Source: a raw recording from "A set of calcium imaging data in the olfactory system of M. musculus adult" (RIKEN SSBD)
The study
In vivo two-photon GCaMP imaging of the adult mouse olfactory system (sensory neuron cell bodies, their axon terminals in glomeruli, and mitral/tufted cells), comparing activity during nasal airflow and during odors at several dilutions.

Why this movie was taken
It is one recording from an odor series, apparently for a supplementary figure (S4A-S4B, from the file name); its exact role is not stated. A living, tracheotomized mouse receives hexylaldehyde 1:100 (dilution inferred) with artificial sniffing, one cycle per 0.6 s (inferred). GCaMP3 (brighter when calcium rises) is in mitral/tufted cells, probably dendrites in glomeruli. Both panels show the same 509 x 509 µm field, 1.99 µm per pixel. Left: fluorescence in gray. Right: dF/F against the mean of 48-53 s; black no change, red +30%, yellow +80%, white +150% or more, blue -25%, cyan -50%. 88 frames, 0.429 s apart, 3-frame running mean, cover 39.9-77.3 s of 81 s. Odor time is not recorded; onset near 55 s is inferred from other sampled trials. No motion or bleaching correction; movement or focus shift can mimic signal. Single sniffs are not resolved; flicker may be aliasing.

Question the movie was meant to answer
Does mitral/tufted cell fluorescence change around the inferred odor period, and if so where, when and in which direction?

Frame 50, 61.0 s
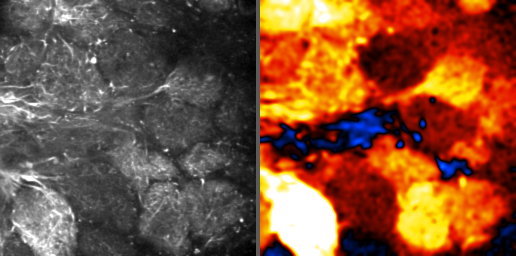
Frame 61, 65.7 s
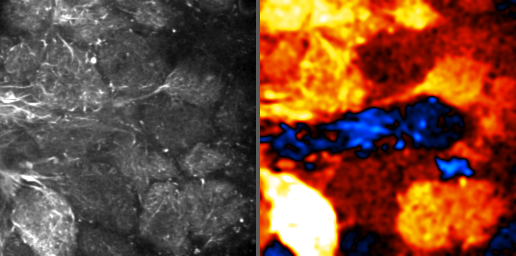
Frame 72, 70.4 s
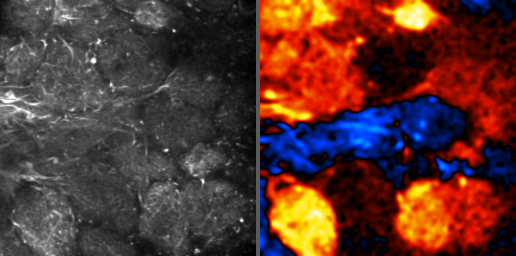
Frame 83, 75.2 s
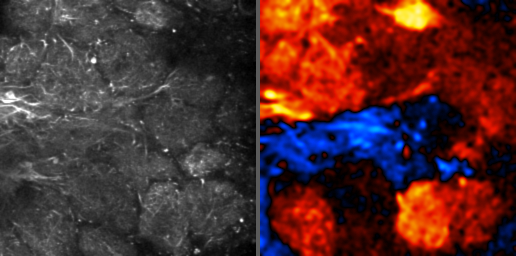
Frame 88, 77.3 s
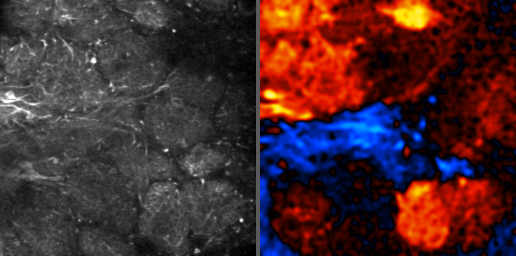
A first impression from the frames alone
One apparent glomerulus splits into a persistently suppressed bright core and an excited surround. Seen: the whole tuft brightens at 55.8-56.7 s. From about 58 s a small star-shaped patch falls below reference and stays there to the end, while adjoining parts of the same rounded territory remain raised for seconds. The patch lies over the brightest dendrites at rest, and its time course resembles the strands rather than its surround. My notes averaged this into a fall to zero. Inference: sister mitral/tufted dendrites in one glomerulus may be driven with opposite sign, or bright dendrites of another glomerulus may overlap in depth. A small displacement of a very bright structure could also leave a negative patch.

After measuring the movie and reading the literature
Bright dendrite patch dims while its neighbor stays bright
In two of two recordings of one odor in one field of a mouse's olfactory bulb, a patch of unusually bright nerve-cell dendrites first brightened, then fell about a third below its resting level while dendrites touching it stayed brighter than at rest; whether both belong to one glomerulus is not known.

The question that matters most, whether this is one glomerulus or two, cannot be answered from a single optical plane. What can be said is narrower: in one tuft, in two of two trials of one odor, two touching parts end with opposite signs.

The tuft at lower right contains a patch more than twice as bright at rest as the dendrites beside it. Near 55 s both parts brighten by similar raw amounts. The patch crosses its resting level at about 59 s and reaches about -36% by 66-68 s, while the neighboring part is still up 36% then and 23% at the end. After registration, all 366 patch pixels are down and all 567 neighboring pixels up at 60-66 s in both movies. Masks drawn without using the response give the same answer, with 273-275 of 298 and 270-272 of 272 pixels. Raw brightness splits too, by -27 and +24 units. Movement is at most 0.3 pixel, and averaging over three frames cannot make a split of over 40 frames.

Two parts of the first reading fail. The raised part lies beside the patch and does not surround it. And the patch steps up by about 0.13 at 68-70 s, which the strands it otherwise resembles do not do.

The best reading is that bright, perhaps tonically active, output-cell dendrites are excited and then fall below rest, next to dendrites that stay raised. Only the fluorescence change is seen; tonic firing, inhibition, loss of drive and undershoot are untested. Brightness alone is not the rule, as 17 of 63 bright spots elsewhere fall and 28 rise.

Several measurements speak against a single glomerulus, or fail to support it. The link between the two parts, after removing shared signals, is +0.42 in one trial and -0.20 in the other before odor, and near zero during the response. None of the nine other territories surveyed shows both signs. The shallow internal boundary favors one unit, but territories taken as separate also lack gaps. I lean to two abutting or overlapping glomeruli.

If there are two, excited and suppressed glomeruli side by side are already known (PMC11908152). If one, mixed signs among sister cells are already known from identified cells (PMC5890244), and only the spatial division within a tuft would be new. The source paper was not readable and may plot this field.

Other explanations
1. Two abutting or depth-overlapping glomeruli (about 65%). For: of ten territories surveyed, the target is the only one with clearly falling and clearly rising pixels together (22% down, 51% up; 0% down in the other nine), which fits a drawn outline that spans two units, though it fits a special tuft equally. Pre-odor, once the elongated tuft and strands are removed, the core-surround link is inconsistent (+0.42 movie 8, -0.20 movie 9), while the core stays linked to strands (0.64, 0.77). Against: the internal valley is only up to 0.20, versus 0.56-0.72 to the elongated tuft; but territories taken as separate also lack gaps (0.06-0.11; 0.15-0.29).
2. Sister dendrites in one glomerulus (about 35%). For: near-common onset, similar raw peak, one outline at the peak. Against: onset is common across the field, and the 3-frame running mean blurs order; partial correlations in 58-77 s are only 0.14 and 0.01.
3. Same drive, faster adaptation or undershoot: compatible with either, not separable.
4. Movement, focus or bleaching (under 5%). Against: persists after registration; static puncta stable and fine pattern kept; repeats, and the resting level is similar in both trials. A pure z-shift has no direct test, but seven of 14 of the brightest maxima outside the core do not fall.
5. Ratio or stray-light effect (under 5% as whole cause). Against: raw brightness splits; brightness-matched pixels differ by position.

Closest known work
Nearest: PMC5890244 (opened, keyword passages). Sister mitral/tufted cells of the M72 glomerulus are diversely excited or inhibited for ligands other than the strongest (about a third each, the rest unresponsive). Same: mixed sign in one glomerular unit. Differs: identified cells, electrical recording, awake. Left as new, if the tuft is one glomerulus: the mixture seen as a compact spatial division of a tuft.
PMC6597857 (opened): sister tufted cells differ in timing; suppression is sparse and its detection depends on baseline activity. Differs: mostly somata, single inhalations; no opposite-signed tuft regions in passages read.
PMC11908152 (opened): excited and suppressed mitral/tufted glomeruli side by side. If there are two glomeruli here, this already covers the finding.
PMC4219419 (opened): cites Dhawale 2010 and Kikuta 2013 for distinct profiles within a module (neither opened) and shows slow modulation in long odors.
PMC4585128 (abstract only): habituation after 30 s odor; no sub-glomerular split in the abstract.

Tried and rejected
Gap test: not decisive, since other territories lack gaps. Pre-odor seed maps: core and surround stand out together in movie 8, much less in movie 9, and both follow a broad band of strands that could come from row-timed aliasing. Partial correlations: inconsistent. Adding surround to strands raises the core's R2 only from 0.83 to 0.86 and 0.87 to 0.89, as other tufts do. Generality: 1 of 10 surveyed territories shows both signs, so no claim about tufts in general; the territories are hand-placed discs, apart from the target ellipse. First shift script failed; last search refused at the limit.
Processing: the 3-frame running mean and light smoothing cannot make a split that lasts 41-43 frames and 366 pixels, but they blur onset order and the boundary. The movie is an excerpt ending at 77.3 of 81 s, so recovery is unseen within a trial. A single optical plane cannot exclude overlap in depth.

